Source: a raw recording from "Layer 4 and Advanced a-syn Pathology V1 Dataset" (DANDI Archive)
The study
Alpha-synuclein preformed fibrils, which seed Lewy-like aggregates, were injected into mouse primary visual cortex (V1), and neuronal calcium was imaged there in vivo: layer 4 at 3-6 months after injection, and another mouse line at 11-13 months. The file does not say whether this mouse got fibrils or was a control.

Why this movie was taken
It is one of many runs collected to follow V1 activity; this one is a spontaneous activity run at 6 months in a live Scnn1a-Cre:GCaMP8s mouse. Two-photon imaging of GCaMP8s, mainly in layer 4 excitatory neurons; it brightens when they fire and does not label aggregates. Left: fluorescence, fixed contrast. Right: same field, dF/F above each pixel's 30th percentile in this clip, black 0% to white +84%, dim pixels damped; fine speckle is noise and embossed edges are tissue motion. The clip is a 59.6 s excerpt (raw frames 2022-2621 of 3000, 10 per s), 4 averaged per frame, so 150 frames about 0.4 s apart. Frames were rigidly aligned (largest shift 6 px) and smoothed; bleaching was not corrected. Scale not recorded; the picture may be rotated or mirrored.

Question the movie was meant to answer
During a spontaneous activity run, which cells, if any, change in brightness, when, and are the changes isolated or shared across the field?

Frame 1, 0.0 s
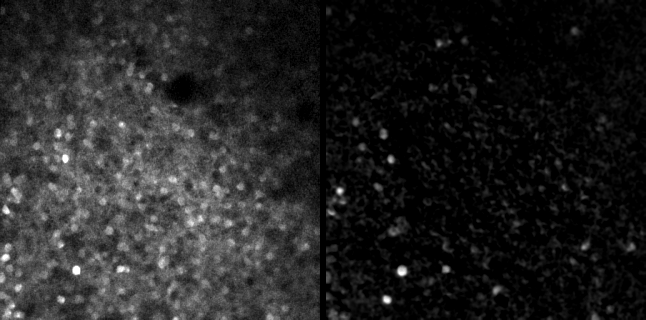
The field holds a dense sheet of layer 4 excitatory neurons in V1, the cells that receive much of the thalamic visual input and pass it on, largely to layer 2/3. Spikes open voltage-gated calcium channels, calcium binds GCaMP8s in the soma, and the cell brightens, then dims over a fraction of a second or longer as calcium is pumped out. Packed small cell bodies sit in a hazy glow that is probably neuropil plus out-of-focus cells. The round, signal-free gap is probably a blood vessel in cross-section, and the dimmer tissue beyond it may reflect weaker expression, shadowing or a tilted plane.

With no stimulus driving them, these neurons fire from ongoing thalamic and recurrent cortical input that shifts with behavioural state. The run asks whether that firing is sparse or shared; whether synuclein seeding alters it cannot be judged here, since this animal's treatment is unknown.

At this moment activity is sparse: perhaps a dozen somata stand clearly above their own baseline, mostly on the side away from the dim tissue, while most neighbours stay near theirs. Several bright cells in the raw image are also high in dF/F, so calcium is elevated there, though one frame cannot show when they began firing.

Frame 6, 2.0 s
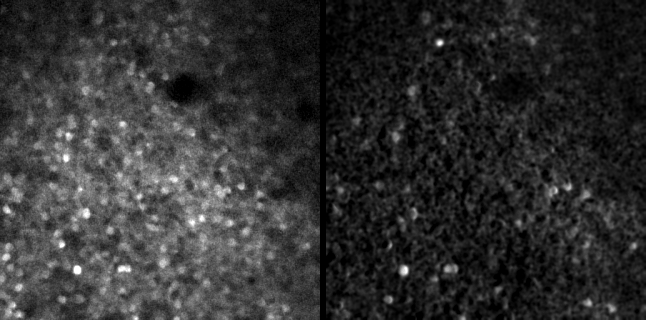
Layer 4 neurons are firing on separate schedules, so the activity stays sparse but changes membership. The cells near the edge away from the dim tissue that were high at the start fall toward baseline over about a second, as expected when spiking stops and calcium is cleared. Another lower cell fades more gradually. Meanwhile a lone neuron on the far side of the field rises by 0.8 s and stays high, and a cell beside an already active neuron joins it, making a lasting bright pair. One strong neuron stays elevated throughout, more likely through repeated spiking than a single spike.

At 2.0 s a few neighbouring somata near the dim tissue rise together amid a faint, wider haze. Shared local input could drive both soma and neuropil, but some of these cells look crescent-shaped, so a small tissue shift could account for part of it. The vessel keeps its outline in the raw signal and only stands out more against the haze, so it gives no support for a change of depth. A shared event is not yet established.

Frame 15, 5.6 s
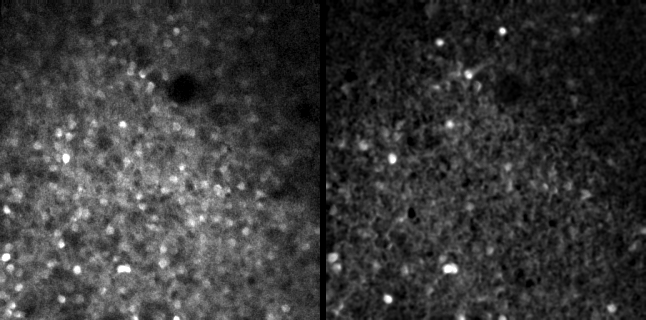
Layer 4 neurons continue to take turns, and calcium rises in one cell as it clears from another. The strong neuron I described as sustained fades over about 2 s from 2.4 s, so its spiking has probably slowed or stopped. A cell nearby, bright at the start, brightens again by 3.6 s. In the lasting pair, one member climbs from 4.4 s and both are strong by 5.6 s; shared input could explain this, but so could signal spilling between touching somata. A neuron far across the field switches on from 4.4 to 4.8 s, near the lone cell that is still active.

At 5.6 s another soma flares, as does a cell beside the vessel with a thin streak, perhaps a dendrite filling with calcium. One neuron that peaked at 2.0 s loses signal steadily and is flat by 4.0 s, a graded fall that fits calcium clearing as its firing subsides. It stands out as a dark spot from 4.4 s only because the haze rises around it.

Two members of the 2.0 s cluster remain raised until about 3.2 s, so at least those two were probably firing and not only shifted into view. The haze flickers between frames, and no field-wide soma event is evident.

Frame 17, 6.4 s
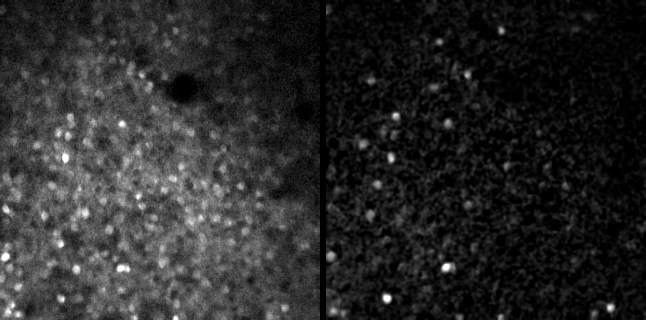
The background signal between layer 4 somata drops across the field by 6.4 s, as it would if neuropil activity had eased, though the tissue settling back to its usual depth is an equally good explanation. The neuron that had settled to a quiet level brightens by about 15% at 6.4 s while the tissue around it dims, so it is not simply following the haze; renewed spiking or sharper focus on that cell could do this. The streak by the vessel is gone by 6.0 s while its soma stays bright until then, so it too may have been a process passing through focus.

Individual cells still change separately. Within the lasting pair, one member dims by 6.4 s while the other stays strong, so they are distinct neurons whose earlier overlap was not just signal spill. A few somata on the side away from the dim tissue brighten at 6.4 s. They could be newly firing, but their shared timing with the haze drop leaves motion open.

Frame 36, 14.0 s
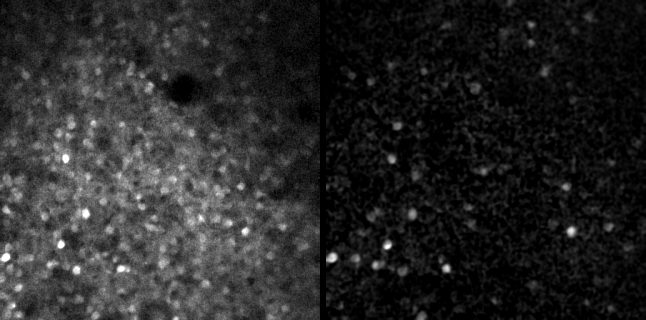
Layer 4 firing stays sparse, but most of the active set turns over, with about two thirds of the cells active at 6.4 s no longer so at 14.0 s. Two neurons already bright at 6.4 s, on the side away from the dim tissue, hold through 8.8 s, one growing stronger, so they were probably firing repeatedly rather than only moving into focus. Several others had faded by 7.6 s. Around 8.4 to 8.8 s more cells on that side are active together, and most fall by 10.4 s. They look smeared sideways at 8.4 s, so tissue movement probably contributes, though a brief rise in shared input is possible.

The lasting pair separates further: both members are low at 7.6 s and partly recover by 8.8 s, but only one is strong at 10.4 s and it stays up. New neurons then start at different times, one by 11.6 s and others by 12.8 s, including a far cell that remains bright at 14.0 s. Meanwhile an edge neuron, low since about 11 s, flares again.

The haze falls at 7.6 s and rises at 12.8 s with embossed edges, so motion explains at least part of it. About a third of the somata that vary are raised at 12.8 s, more than at any earlier moment, so some shared drive is possible there.

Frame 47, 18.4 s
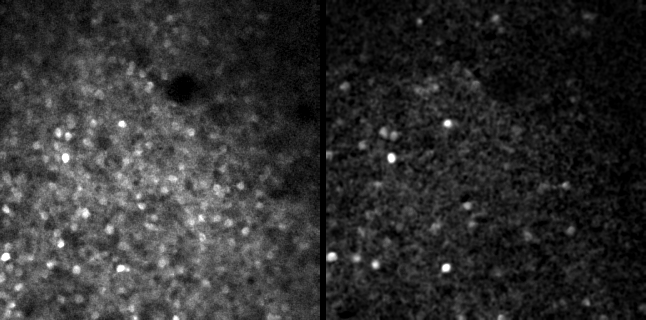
Layer 4 neurons are now firing in longer, overlapping bouts, each on its own schedule. One soma is faint at 15.6 s and climbs to strong by 18.4 s. The cell below the small cluster of adjacent neurons dips at 14.8 s, then also builds to its brightest at 18.4 s, and a third steps up at 16.0 s and holds. GCaMP8s is known to respond to spikes within a fraction of a second, so ramps this slow probably mean repeated or accelerating spiking with calcium accumulating.

Other neurons go quiet meanwhile: the far cell bright at 14.0 s drops by 14.8 s, and another fades from 15.6 s to near baseline by 17.6 s. A cell beside the vessel flares at 14.8 s and wanes over about 3 s. In the cluster, one neuron leads at 14.8 s and its neighbour overtakes it by 16.8 s. These opposite changes argue against focus drift as the common cause.

The neuropil haze brightens regionally at 16.0 s and more broadly at 18.4 s, without recruiting most somata.

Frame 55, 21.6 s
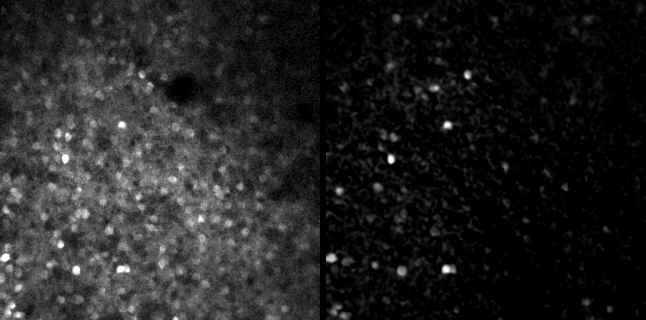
Layer 4 neurons keep mixing sustained bouts with brief ones. The two strongest cells from 18.4 s stay high through 21.6 s, apart from one dipping briefly at 19.6 s, so their spiking probably continued. In a touching pair, the dimmer partner rises at 18.8 s and stays up beside its strong neighbour.

Other neurons change separately. A cell beside the vessel climbs quickly at 20.0 s, peaks at 20.4 s and then eases slowly, keeping about three quarters of its peak at 21.6 s, so some spiking probably continued after the initial burst. Near the pair, one soma builds gradually from 19.6 s to 21.2 s while another wanes to faint by 21.6 s. Two adjacent neurons toward the dim tissue, clear at 19.6 and 20.4 s, are back near baseline by 21.2 s.

The haze drops abruptly at 21.6 s, most on the dim-tissue side, while the strongest somata persist. Quieter neuropil or a slight tilt in focus could explain this, so it is not evidence of neurons falling silent together.

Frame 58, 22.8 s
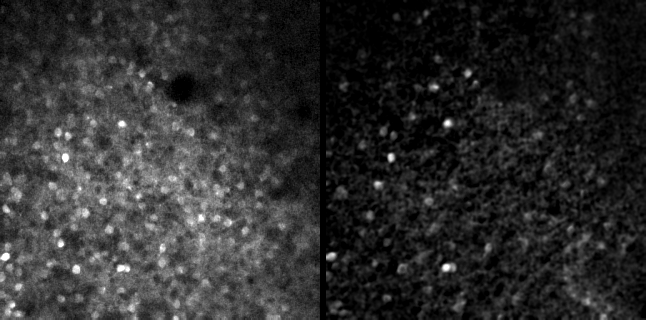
The tissue between layer 4 somata brightens again on the dim-tissue side, reversing the drop at 21.6 s. The haze builds over about 1.2 s and is strongest there by 22.8 s, with few somata joining it. Neuropil can rise this way when incoming axons and local dendrites are active without most cells spiking. However, a curved bright band appears at the far margin of the field, and the strongest cells shift slightly in step, so a focus tilt is at least as likely. The fall and return together look more like tissue moving away and back than neurons silencing and restarting.

Against this, individual neurons keep their own schedules. The touching pair and two strong cells nearer the vessel stay high, probably through continued firing. One neuron on the side away from the dim tissue climbs steadily to 22.8 s, while an edge cell fades after 22.0 s and a soma near the pair wanes to a faint rim. Several small somata newly visible at 22.8 s could be firing or coming into focus.

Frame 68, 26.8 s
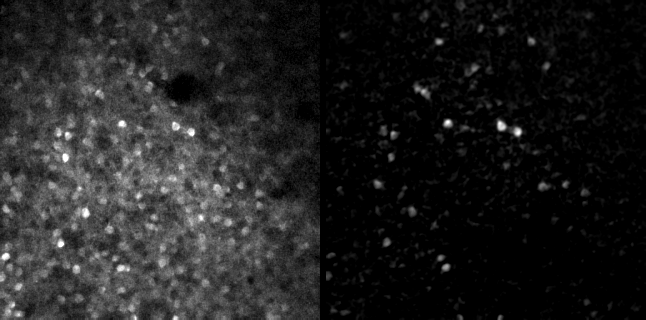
Two neighbouring layer 4 neurons near the vessel start firing close together. Both are weak at 25.6 s, after one had briefly brightened at 25.2 s; they climb at slightly different moments and both are strong by 26.8 s. They do not touch and the surrounding haze is low, so signal spill or a general rise in background is unlikely. Shared local input or coupling is possible, though one joint rise could be coincidence.

Older bouts wind down meanwhile. The two strong cells nearer the vessel hold until 24.0 s and dim by 24.8 s; one recovers by 26.8 s while the other stays low, so their spiking has probably diverged. The touching pair fades, its dimmer member first, and a small soma beside it becomes visible from 24.8 s.

The haze spreads over most of the field at 23.6 s, falls by 24.8 s and partly returns at 26.0 s without matching soma recruitment. Such breadth argues against a tilt as the whole cause, but the entire plane changing depth would also be broad, so it does not single out neuropil.

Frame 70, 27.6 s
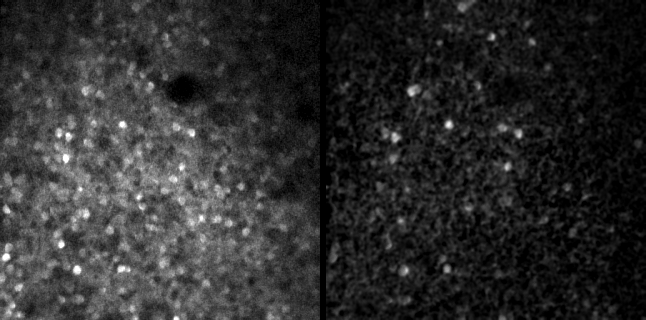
The two neighbouring layer 4 neurons near the vessel end their shared bout at different rates. One drops quickly, to less than half its peak by 27.6 s, while its partner declines more slowly. Their joint rise may still have come from common input, but their firing, or their calcium clearance, did not stay matched. A strong cell nearby holds throughout, so it is probably still spiking.

Other neurons start as these wane. One below the pair climbs through 27.2 s to 27.6 s, and a soma in the small cluster on the side away from the dim tissue brightens. Two somata further from the vessel fade.

The haze builds over nearly the whole field by 27.6 s, again without matching soma recruitment. Neuropil input could be rising. Some somata show crescents or tails, which suggests a small tissue shift for part of it, but the dark tissue beside the vessel keeps its relative brightness, so there is no clear sign of a large change in depth. A cell that appears first as a crescent and then as a round soma is therefore an uncertain onset.

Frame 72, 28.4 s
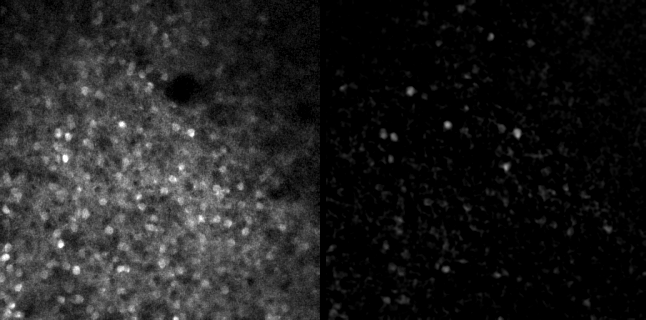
The diffuse signal between layer 4 somata collapses over almost the whole field, mostly by 28.0 s and further by 28.4 s, while about half a dozen neurons stay clearly above baseline. Neuropil calcium could clear this fast once incoming axons and local dendrites quieten, but tissue returning to its earlier depth would look similar, and the small shared displacement of somata allows for that. Either way, it is not a shared silencing of cell bodies.

Haze also adds to each soma's signal, so modest dimming in many cells need not mean less spiking. Changes against that trend are more telling: the strong neuron nearer the vessel is slightly brighter at 28.0 s and remains high, so it is probably still firing. In the small cluster, one neuron fades while its neighbour holds, leaving them nearly equal by 28.4 s. A touching pair loses its fainter member by 28.0 s, and a strong soma far from the vessel falls to near baseline by 28.4 s, more than haze loss would readily explain, so its bout has probably ended.

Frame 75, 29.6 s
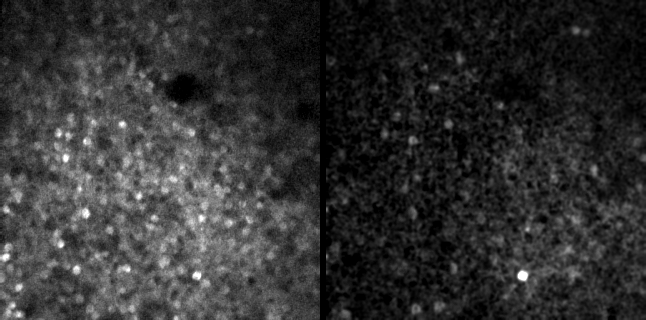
One layer 4 neuron, far from the vessel, starts a sharp burst: it is near baseline at 29.2 s and among the strongest cells by 29.6 s. A jump this fast fits several closely spaced spikes, unlike the slow ramps around 18 s. Its immediate neighbours do not jump with it, so the burst is isolated at the level of cell bodies.

The neuropil haze rises over much of the field in the same step, most around this cell and toward the dim-tissue side. Some soma-sized spots stay dark within it, and the vessel outline barely changes, so rising activity in axons and dendrites is somewhat more likely here than a depth shift, though not proven. The burst may reflect that input, but one coincidence cannot show it.

Two strong neurons nearer the vessel decline from 29.2 s and are lost in the haze by 29.6 s. They fall as background rises, so their firing has probably eased. Two small adjacent somata in the dim tissue brighten at 29.2 s and persist.

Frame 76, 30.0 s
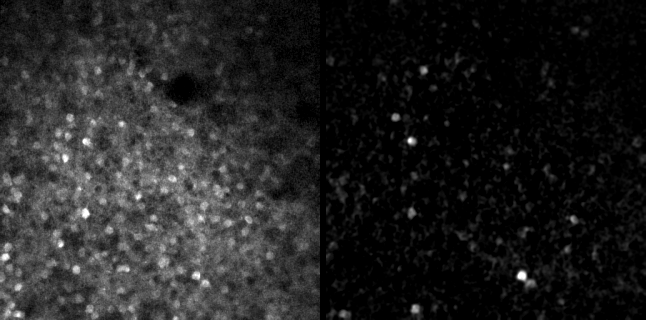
The layer 4 neuron that burst at 29.6 s keeps high calcium at 30.0 s although the surrounding haze has collapsed, so its signal is its own and not borrowed from the neuropil. A soma touching it now brightens. Signal spill is an unlikely cause, because that soma was inconspicuous when the burst cell was already as bright. Local coupling or shared input could recruit it about 0.4 s later, but coming into focus could also reveal it.

On the side away from the dim tissue, three neurons rise as the haze falls, one of them sharply, which suggests renewed firing in separate cells. Others, including the two small somata in the dim tissue, fade with the haze, so their dimming need not mean less spiking.

The haze lasted roughly one frame, and somata look crisper now, so a brief tissue movement is more plausible than I allowed at 29.6 s, though fast neuropil activity remains possible.

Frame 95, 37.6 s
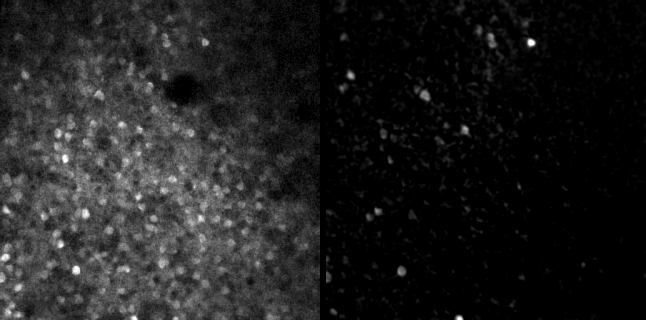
The layer 4 population passes through its quietest stretch so far, with roughly half as many somata raised as in the first half-minute. The neuron that burst at 29.6 s winds down over several seconds: it dims by 31.2 s, falls further by 32.4 s and is near baseline by 35.2 s, with only a weak return at 36.4 s. Its tail is long enough to suggest some continued spiking before calcium cleared. The touching partner dims sooner, so the two did not share a full bout.

Between 32.0 and 32.8 s almost every soma is near baseline. The fixed tissue pattern looks unchanged then, so this shared lull probably reflects reduced firing and not lost focus; a shift in behavioural state or common input is a guess. By 33.6 s scattered neurons have started again. Two in mid-field are gone by 35.2 s, while an edge neuron builds to a peak at 35.2 s and then declines. Beyond the vessel, in the dim tissue, one neuron is strong at 33.6 s and fades; its neighbour is moderate at 35.2 s, weaker at 36.4 s and strongest at 37.6 s. This sequence looks like separate firing.

Haze comes and goes at 31.2 and 33.6 s without broad soma recruitment. Doubled, streaky cells near the vessel at 37.6 s suggest tissue motion, so their rises are uncertain.

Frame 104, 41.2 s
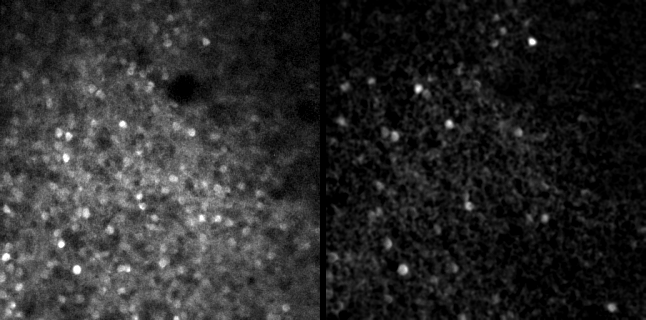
Layer 4 neurons keep mixing long bouts with brief ones. The neuron in the dim tissue that peaked at 37.6 s stays strong through 41.2 s with a slight dip at 38.4 s, so it is probably spiking repeatedly. Two neurons beyond it flare at 38.4 s and fade by 39.2 s. On the side away from the dim tissue, one soma wanes, then recovers at 39.2 s and holds, while one of a touching pair fires sharply at 38.8 s and has largely cleared by 40.0 s.

Two separated mid-field neurons jump together at 40.8 s. One holds, while the other falls by 41.2 s although the haze persists, so neuropil spill does not explain its signal; shared input or coincidence could explain the joint onset.

The streaky doublet nearer the vessel resolves into adjacent somata, with one taking over from the other. At least part of what I attributed to motion there was probably firing.

Haze is low at 40.0 s and broad by 41.2 s, yet the vessel stays round and few somata join, making neuropil activity plausible but not proven.

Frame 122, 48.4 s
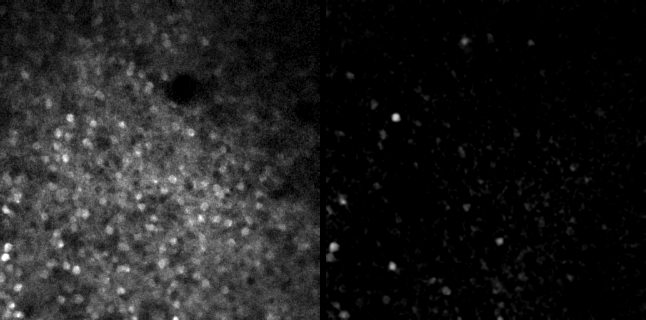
Layer 4 neurons start and end bouts separately, while the background between them swells and collapses. The long bout in the dim tissue winds down from 42.4 s to faint by 43.6 s, with a weak return at 46.0 s and a clearer one at 46.8 s. A neuron beside the vessel, moderate at 41.2 s, flares at 42.4 s and has mostly cleared by 43.6 s, as after a short burst. Another, on the side away from the dim tissue, is strong at 43.6 and 44.8 s, weakens through 47.2 s and is strong again at 48.4 s with the haze gone, so it probably resumed spiking.

Three separated neurons are bright together at 46.0 s, and three others at 47.2 s. The tissue moves most at 46.4 s, when the whole field blurs, and edge cells are still smeared at 47.2 s, so shared input cannot be read from these moments. Two of the later three stay strong at 47.6 s as sharp somata with the haze low, so they were probably firing.

Only a few somata are raised at 44.0 s and again at 48.4 s. The fixed tissue pattern is ordinary at 48.4 s, so that lull is probably a real drop in firing, though a few neurons stay active.

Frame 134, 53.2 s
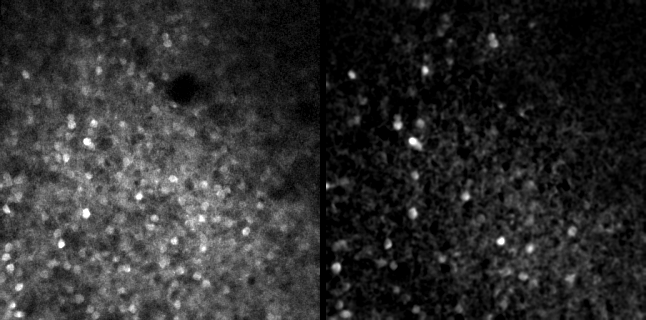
Layer 4 activity sinks to its lowest in this stretch at 49.6 to 50.0 s, then restarts cell by cell while the haze is low, so the onsets are probably real firing. One neuron on the side away from the dim tissue goes from near baseline at 50.0 s to strong at 50.8 s and remains clearly elevated, as in a burst followed by continued spiking. An edge cell joins at 50.8 s, and another neuron between it and the vessel at 51.6 s.

Meanwhile the neuron that had resumed by 48.4 s holds through 51.6 s and drops at 52.4 s; a soma next to it is the brighter one by 53.2 s. A nearby cell builds gradually from 50.8 s and is strong at 53.2 s, with a touching partner now visible.

Haze rises briefly at 49.2 s on the dim-tissue side, then broadly at 53.2 s as several mid-field somata brighten. Shared input could drive both. The dark tissue beside the vessel is unchanged, so a large depth shift is not supported, though a small one cannot be excluded.

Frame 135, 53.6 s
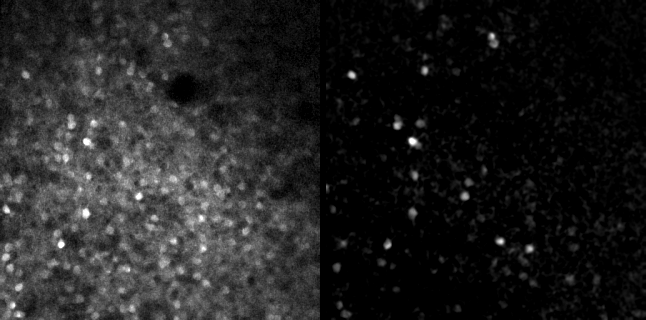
The diffuse signal between layer 4 somata collapses again within 0.4 s, most clearly in mid-field and toward the dim tissue, while a dozen or more neurons keep elevated calcium. The dark tissue beside the vessel keeps its shape and relative brightness, so quieter neuropil and a small change of depth both remain possible. The haze at 53.2 s was brief and is weak evidence for a shared input.

Against this falling background, an edge neuron and a close pair near the vessel brighten slightly, so they are probably still spiking. The strong neuron with the touching partner holds. In mid-field, the brightest soma dims while its neighbour stays nearly as strong, and a cell nearer the dim tissue drops to a faint patch; its bout may have ended, but lost haze or focus could exaggerate this. A soma beside another active neuron becomes clearer, which could be firing or better focus.

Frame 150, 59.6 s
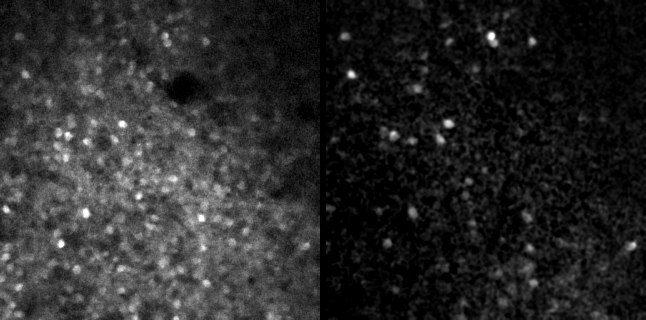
Layer 4 firing builds over several seconds to a plateau of shared activity at 56.0 to 57.6 s, with about a quarter of the varying somata raised, then eases and shifts to a different set of cells. At 56.8 s several separated neurons in mid-field and toward the dim-tissue side are strong together. Two of them are sharp, round somata that have largely faded by 57.6 s, as expected from short bursts followed by calcium clearance. Another is strong from 55.6 s and wanes through 59.6 s, so onsets and durations differ. Shared input may have favoured this cluster of bouts, but most neighbours did not join.

The strong neuron with the touching partner fades by 55.6 s, partly recovers at 57.6 s and fades again, while an edge neuron dips and then stays strong through 59.6 s. At 58.4 s haze and many somata are dimmer, but some twenty cells remain raised, so this is an easing and not a silence. By 59.6 s two neighbouring somata and one of the close pair near the vessel are strong, probably newly firing.

Across the clip most cells keep their own schedules, yet the number active swells and falls more than independent firing would predict. A slow shared influence is therefore likely, without any event recruiting the whole field.

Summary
Layer 4 excitatory neurons receive much of V1's thalamic input and excite one another. Without a stimulus, ongoing input still makes some spike; calcium enters, GCaMP8s brightens, and the signal fades as calcium is cleared. At 0.0 s only about a dozen somata stood clearly above baseline. Membership then turned over, by about two thirds between 6.4 and 14.0 s. Some neurons ramped over seconds and stayed high (15.6-21.6 s), probably through repeated spiking. Others fired in shorter bouts: one flared at 42.4 s and had mostly cleared by 43.6 s, and the cell that jumped at 29.6 s wound down by 35.2 s. Neighbours sometimes rose together, as near the vessel at 26.8 s, but their declines differed. Overall activity also rose and fell: fairly busy until about 28 s, almost silent at 32.4 s, low at 44.0 and 48.4-50.0 s, and raised again at 56.0-57.6 s. Diffuse haze flickered within single frames, mostly without matching soma recruitment; neuropil activity and small depth shifts both remain plausible. A different mix of cells was active at 59.6 s.

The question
The movie answers this partly. Individual somata clearly change: the frames at 0.0, 18.4, 27.6, 41.2 and 59.6 s show changing sets of active cells while most neighbours stay near baseline. Single onsets are mostly isolated and staggered, with the 29.6 s burst the clearest example. On top of this there is a slow shared component: of 110 varying somata, 3 were raised at 32.4 s and about 30 at 12.8 and 56.8 s, a wider swing than when each cell's timing is shuffled. The lulls at 32.4 and 48.4 s come with an unchanged tissue pattern, so lost focus is unlikely. Fast groupings at 26.8 and 40.8 s involve few cells, and shared input is not distinguished from coincidence. The haze is shared across much of the field (27.6-28.4 and 53.2-53.6 s), but its source is uncertain. No event recruits all somata. Spike counts and any effect of synuclein cannot be judged here.

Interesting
1. Some neurons recur. One mid-field soma is high at 18.4, 27.6, 41.2 and 59.6 s, and one beyond the vessel is moderate at 27.6 s and high at 41.2 and 59.6 s. They may receive stronger drive or be more excitable. Recurrence is fairly certain, its cause is not. Per-cell event rates across whole runs, with stimulus runs, would test whether the bias persists.

2. Haze and somata dissociate quickly but agree slowly. Large one-frame haze steps often leave the number of active somata almost unchanged, as at 29.6 s, yet over several seconds the two tend to rise and fall together. If the haze is neuropil, it could report state-linked input that only sometimes makes cell bodies spike. Confidence is low, because motion or optical changes fit several episodes and similar flicker appears in another run of this mouse and in another animal. A calcium-independent reference fluorophore, with pupil and running records, would separate these.

3. Some somata stay bright in the raw image with weak dF/F, including one away from the dim tissue at 27.6 s. This could mean sustained firing, raised resting calcium or high expression. The mismatch is fairly clear, since the percentile baseline hides steady signal; its meaning is unknown. Lifetime calcium imaging or targeted recording could decide, then known fibril and control animals could be compared.

